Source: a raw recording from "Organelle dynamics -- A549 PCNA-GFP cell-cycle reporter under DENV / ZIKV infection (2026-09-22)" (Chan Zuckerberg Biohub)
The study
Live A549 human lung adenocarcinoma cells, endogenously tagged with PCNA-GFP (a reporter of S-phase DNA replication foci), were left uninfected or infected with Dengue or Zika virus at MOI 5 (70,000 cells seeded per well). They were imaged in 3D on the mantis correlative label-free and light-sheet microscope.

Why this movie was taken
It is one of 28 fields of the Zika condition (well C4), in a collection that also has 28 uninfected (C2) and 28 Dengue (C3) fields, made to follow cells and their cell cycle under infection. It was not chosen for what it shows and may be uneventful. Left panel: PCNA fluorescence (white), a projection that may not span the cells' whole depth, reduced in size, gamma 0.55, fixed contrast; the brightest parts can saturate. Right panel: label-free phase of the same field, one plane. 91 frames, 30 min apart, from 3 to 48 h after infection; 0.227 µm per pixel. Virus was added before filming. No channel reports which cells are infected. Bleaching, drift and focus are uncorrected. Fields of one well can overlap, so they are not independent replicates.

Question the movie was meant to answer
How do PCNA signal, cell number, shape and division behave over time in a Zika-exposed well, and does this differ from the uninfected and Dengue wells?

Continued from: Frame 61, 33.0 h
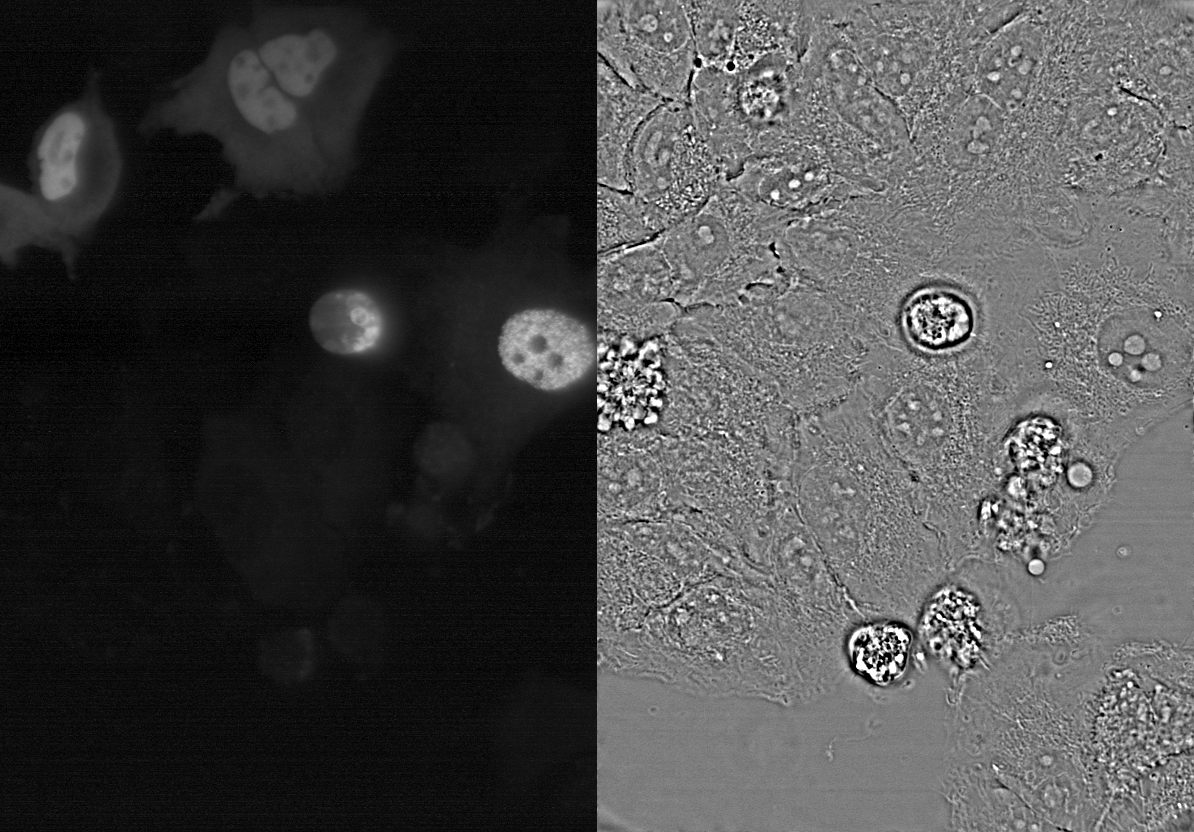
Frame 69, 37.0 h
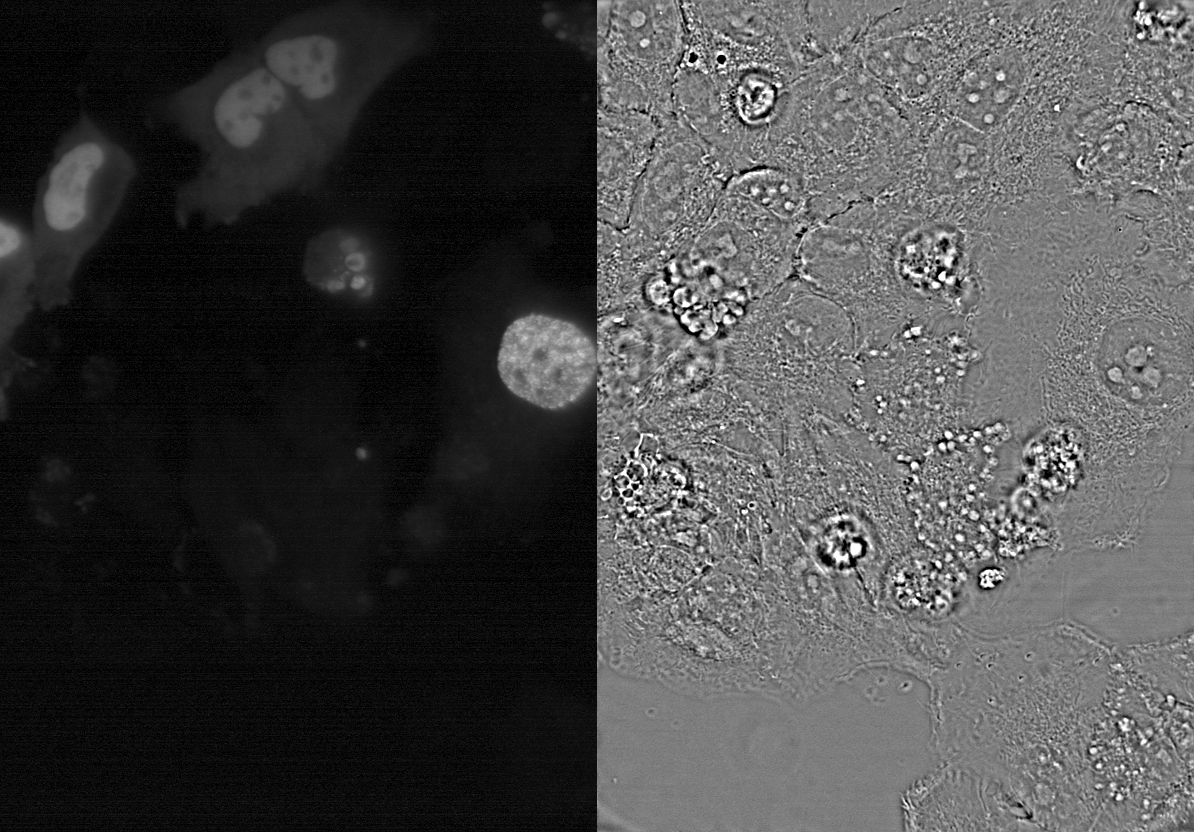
Division and death now run side by side in the island. An untagged central cell rounds by 35.0 h on radial retraction fibres with a chromosome mass inside, and by 35.5 h it has respread as two bleb-rimmed outlines, so it probably divided. Its upper neighbour rounds by 36.0 h, is a joined pair by 36.5 h, and spreads as two bleb-rimmed outlines by 37.0 h, again a division. These blebs resemble those on the labelled daughters as they respread, and the cells' faint fluorescence rises as they round and fades as they flatten, as thickness alone would cause.

Deaths continue elsewhere. Two blebbed clusters stand toward the left edge by 37.0 h, and at the left edge, where a cell blebbed at 33.0 h, a compact refractile body reappears by 35.5 h, so it probably died.

The labelled corpse loses refractility and much of its PCNA signal between 33.5 and 34.5 h, probably secondary necrosis; ring-like nuclear remnants persist. The right central cell remains in S phase, its foci now patchier. The first cell's visible daughter stays smooth, consistent with G1; PCNA-free spaces open in its cytoplasm at 33.5 h and are gone by 36.5 h, so they were transient. A faint seam now runs between the upper daughters, which favours completed cytokinesis. Deaths fit Zika cytopathology, but require comparison with uninfected wells.

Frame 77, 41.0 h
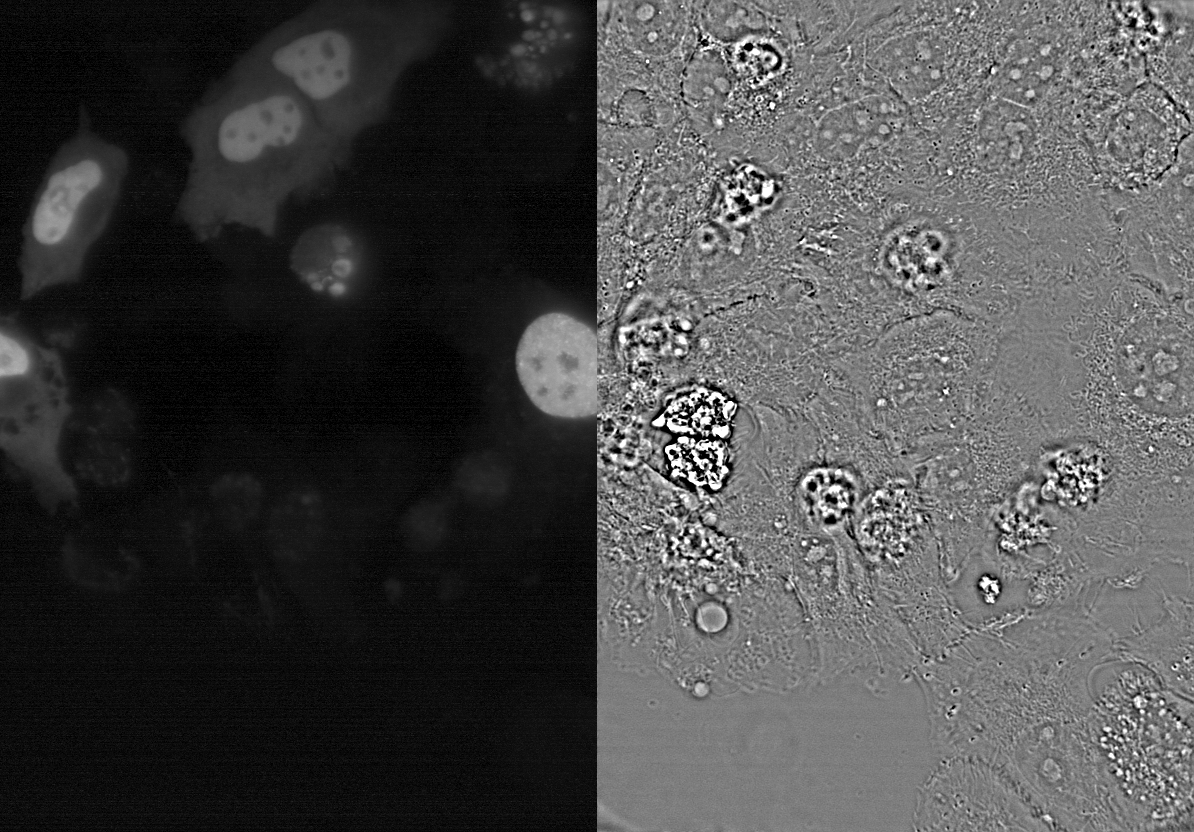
The right central cell stops replicating its DNA and enters apparent G2. Its PCNA foci are still patchy at 39.5 h and have mostly dispersed by 40.0 h, leaving a smooth nucleus with clear nucleoli and a few faint speckles. Its foci were visible for about 9 h, against about 11 h in the two earlier cells, and it never showed the large, intense late-S clusters that each of those held for at least 1 h. Heterochromatin may have been copied less synchronously here, or less completely; part of the nucleus also lies outside the field. The upper daughters stay smooth, and the seam between them persists.

Death continues around them. On the island's left side, a large mass of blebs erupts by 37.5 h, resolves into two blebbed spheres by 38.0 h and compacts by 40.5 h, probably two dying neighbours. A flat cell above collapses by 38.5 h, and one below is blebbed with a clear blister by 40.5 h. The two outlines left by the last central division have flattened into cells with visible nucleoli by 39.0 h, confirming that they are living daughters.

In the labelled cell at the left edge, probably the first cell's other daughter, PCNA-free holes appear in the cytoplasm from about 40.0 h. Zika causes ER-derived vacuoles in other cells (PMC6971992), but engulfed debris or overlapping corpses could explain these.

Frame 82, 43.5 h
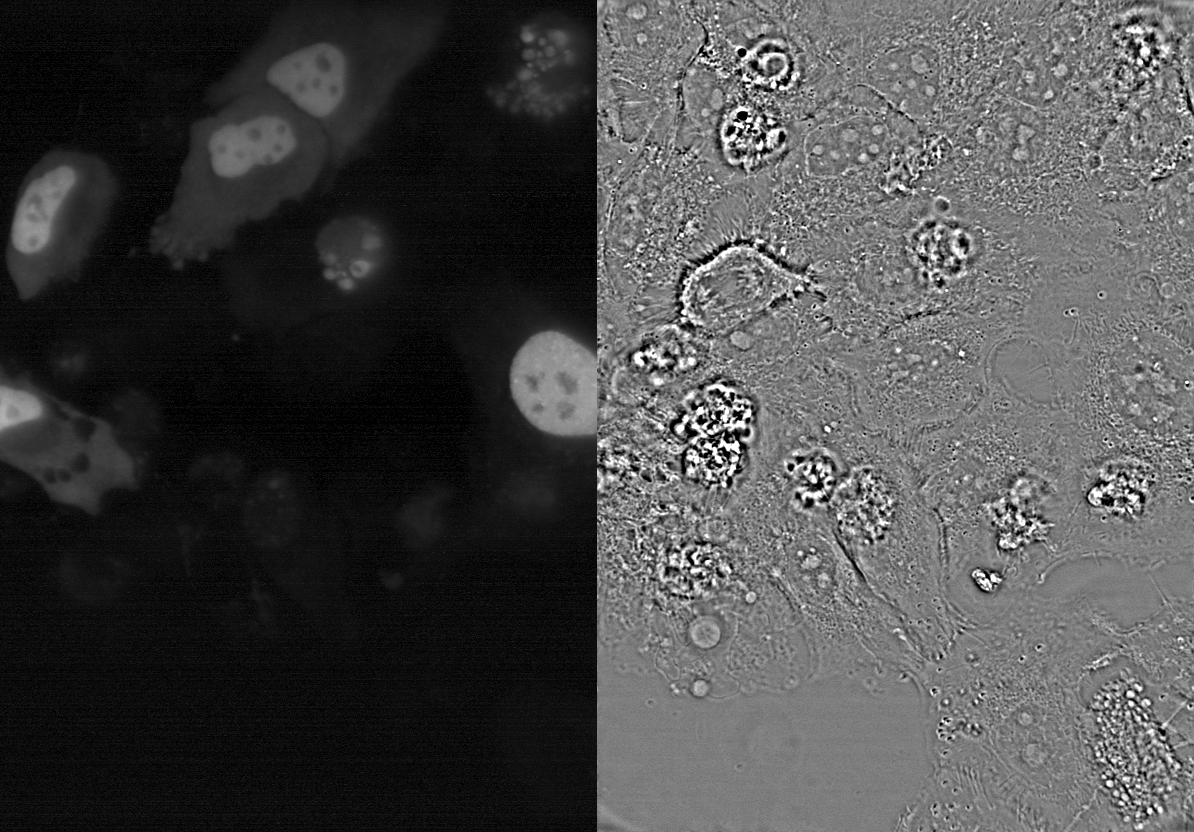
The left-edge labelled cell is filling with PCNA-free, probably membrane-bound compartments while it stays alive and motile. The holes multiply, become rounder and larger, and form an arc beside its intact nucleus, moving with the cell as it drives a broad lamella inward. That weakens overlapping corpses as the explanation. ER-derived vacuoles, as reported in Zika-infected cells (PMC6971992), remain possible, but so do macropinosomes or engulfed debris, and vacuoles also appear in uninfected A549 fields from this experiment.

The right central cell still has a smooth, intact nucleus at least 3 h after its foci dispersed. Its G2 already exceeds the roughly 1.5 to 2.5 h of the first two cells, though one modest delay cannot show arrest. A clear seam separates the upper daughters, so cytokinesis was completed; both stay smooth, consistent with G1, as one draws its lamella into a blebbed tail.

Division also persists. An untagged cell on the left has no clear nucleus at 43.0 h, and by 43.5 h it has rounded on a spiky margin with parallel bands inside that look like separating chromosomes, so it is probably in anaphase. At lower right, a granular cell shrinks more slowly, probably dying.

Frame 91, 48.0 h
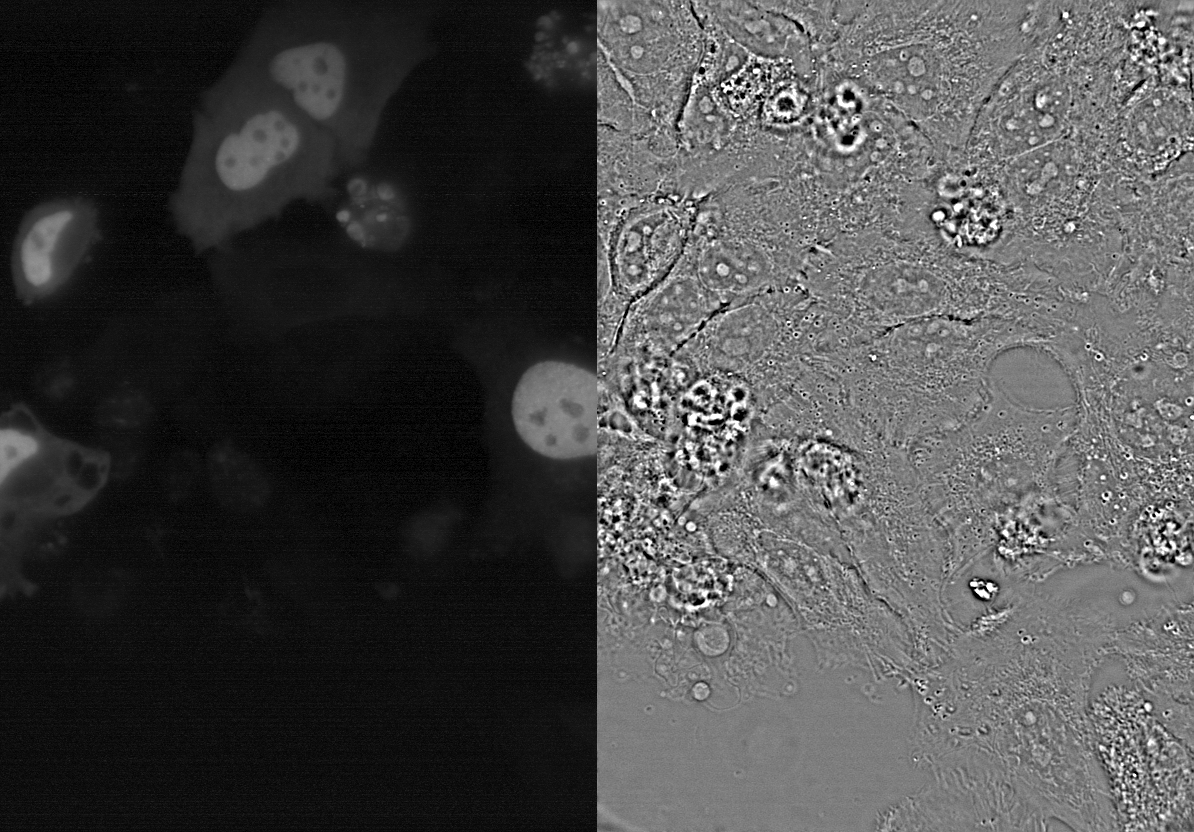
The right central cell is now probably held in G2: its PCNA nucleus stays smooth and intact at least 7.5 h after its foci dispersed, against roughly 1.5 to 2.5 h in the first two cells. DNA damage, incomplete late replication or infection stress could cause this, but one cell cannot separate them. The upper daughters remain smooth, consistent with a G1 of about 19 h, and one respreads its blebbed tail into a lamella.

The upper-left daughter contracts, losing over a third of its spread area from 43.0 h, and its nuclear outline shrinks by about a quarter after 46.0 h, mostly within one 30 min interval. The nucleus, already folded since 21 h, sharpens into a crescent around a PCNA-poor zone that was present before. In infected A549 cells, Zika replication vesicles cluster on one side of the nucleus (PMC13288479) and could occupy such a zone; a crowded Golgi region could too, and the shrinkage may precede death. The left-edge cell's holes enlarge, some perhaps merging, near refractile corpses, so engulfment remains as plausible as ER-derived vacuoles.

The spiky cell has flattened by 44.0 h and two nuclei with nucleoli lie there by 45.0 h, so it divided. Blebbed material spreads at the left edge by 47.0 h, probably further death. Survivors have kept the sheet largely covered, but Zika's contribution needs replicate uninfected wells.

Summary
These A549 cells kept cycling, moving and closing gaps while death mounted around them. PCNA shows the cycle because the clamp is diffuse in G1 and G2 and gathers at replication sites in S phase. The upper-left labelled cell replicated from 3.5 to about 15 h and divided by 17 h. Its neighbour replicated from 13.5 to about 25 h and divided by 28.5 h; daughters that could be followed stayed smooth, consistent with G1. Untagged cells divided throughout, from 9 h to about 44 h.

The left central cell never showed foci and collapsed by 29 h with clumped PCNA, probably by apoptosis. The right central cell waited at least 27 h in G1, replicated from about 31 to 40 h without the bright late clusters seen in the other two, then stayed undivided with a smooth nucleus to 48 h. Probable deaths began by 16 to 20 h and became frequent after 33 h, yet three further divisions occurred then. Survivors and new daughters spread into vacated space, so the sheet stayed largely covered despite the corpses.

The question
Partly. PCNA cycles were well resolved: foci lasted about 11 h in two cells and 9 h in a third, so replication was not obviously blocked. About a dozen or more divisions were visible: two at 9 h, then near 15.5, 17 (two), 18, 20.5 (two), 21, 28, 31.5, 35, 36.5 and 43.5 h. They continued to the end but were outnumbered by probable deaths after 33 h. Blebbed corpses were rare at 16 h, present at 29 h and numerous at 37 and 48 h. Cells crossed the field edges, so net cell number is unresolved. By eye, at six times in three uninfected fields, corpses stayed few and the cells nearly filled the view by 48 h, while a second Zika field and one Dengue field held many late corpses and kept open substrate. That suggests infection-associated death common to both viruses, but there is one well per condition, fields differed in starting density, I did not count corpses blind and no cell is known to be infected.

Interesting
1. The right central cell stayed in apparent G2 for at least 7.5 h, against about 1.5 to 2.5 h in two others, after an S phase that lacked the large late-S clusters. Incomplete heterochromatin replication, DNA damage, viral stress or light exposure could hold it. The delay is clear, the arrest only probable. Longer imaging with γH2AX, cyclin B1 and viral antigen staining would test it.

2. The left-edge cell, probably the first cell's other daughter, accumulated PCNA-free compartments from about 40 h while remaining motile. The upper-left daughter, whose nucleus was folded from 21 h, contracted with a crescent nucleus beside a PCNA-poor zone by 48 h. Zika can form ER vacuoles (PMC6971992) and clusters its replication vesicles on one side of the nucleus in A549 cells (PMC13288479), but vacuoles also occur in uninfected fields here, and macropinosomes, engulfed corpses or a crowded Golgi are equally open. ER and lysosome markers, dextran uptake and NS3 or dsRNA staining would separate these.

3. Deaths often struck neighbours within hours, notably at the lower edge by 20.5 h and on the left side at 37–38 h. Local viral spread, signals from dying cells or shared lineage could explain this; chance is not excluded. Mitotic cells here also round and bleb, so a single frame can mistake division for death; only respreading as two cells separates them. Spatial statistics across all three wells, a caspase reporter and an infection reporter would test it.

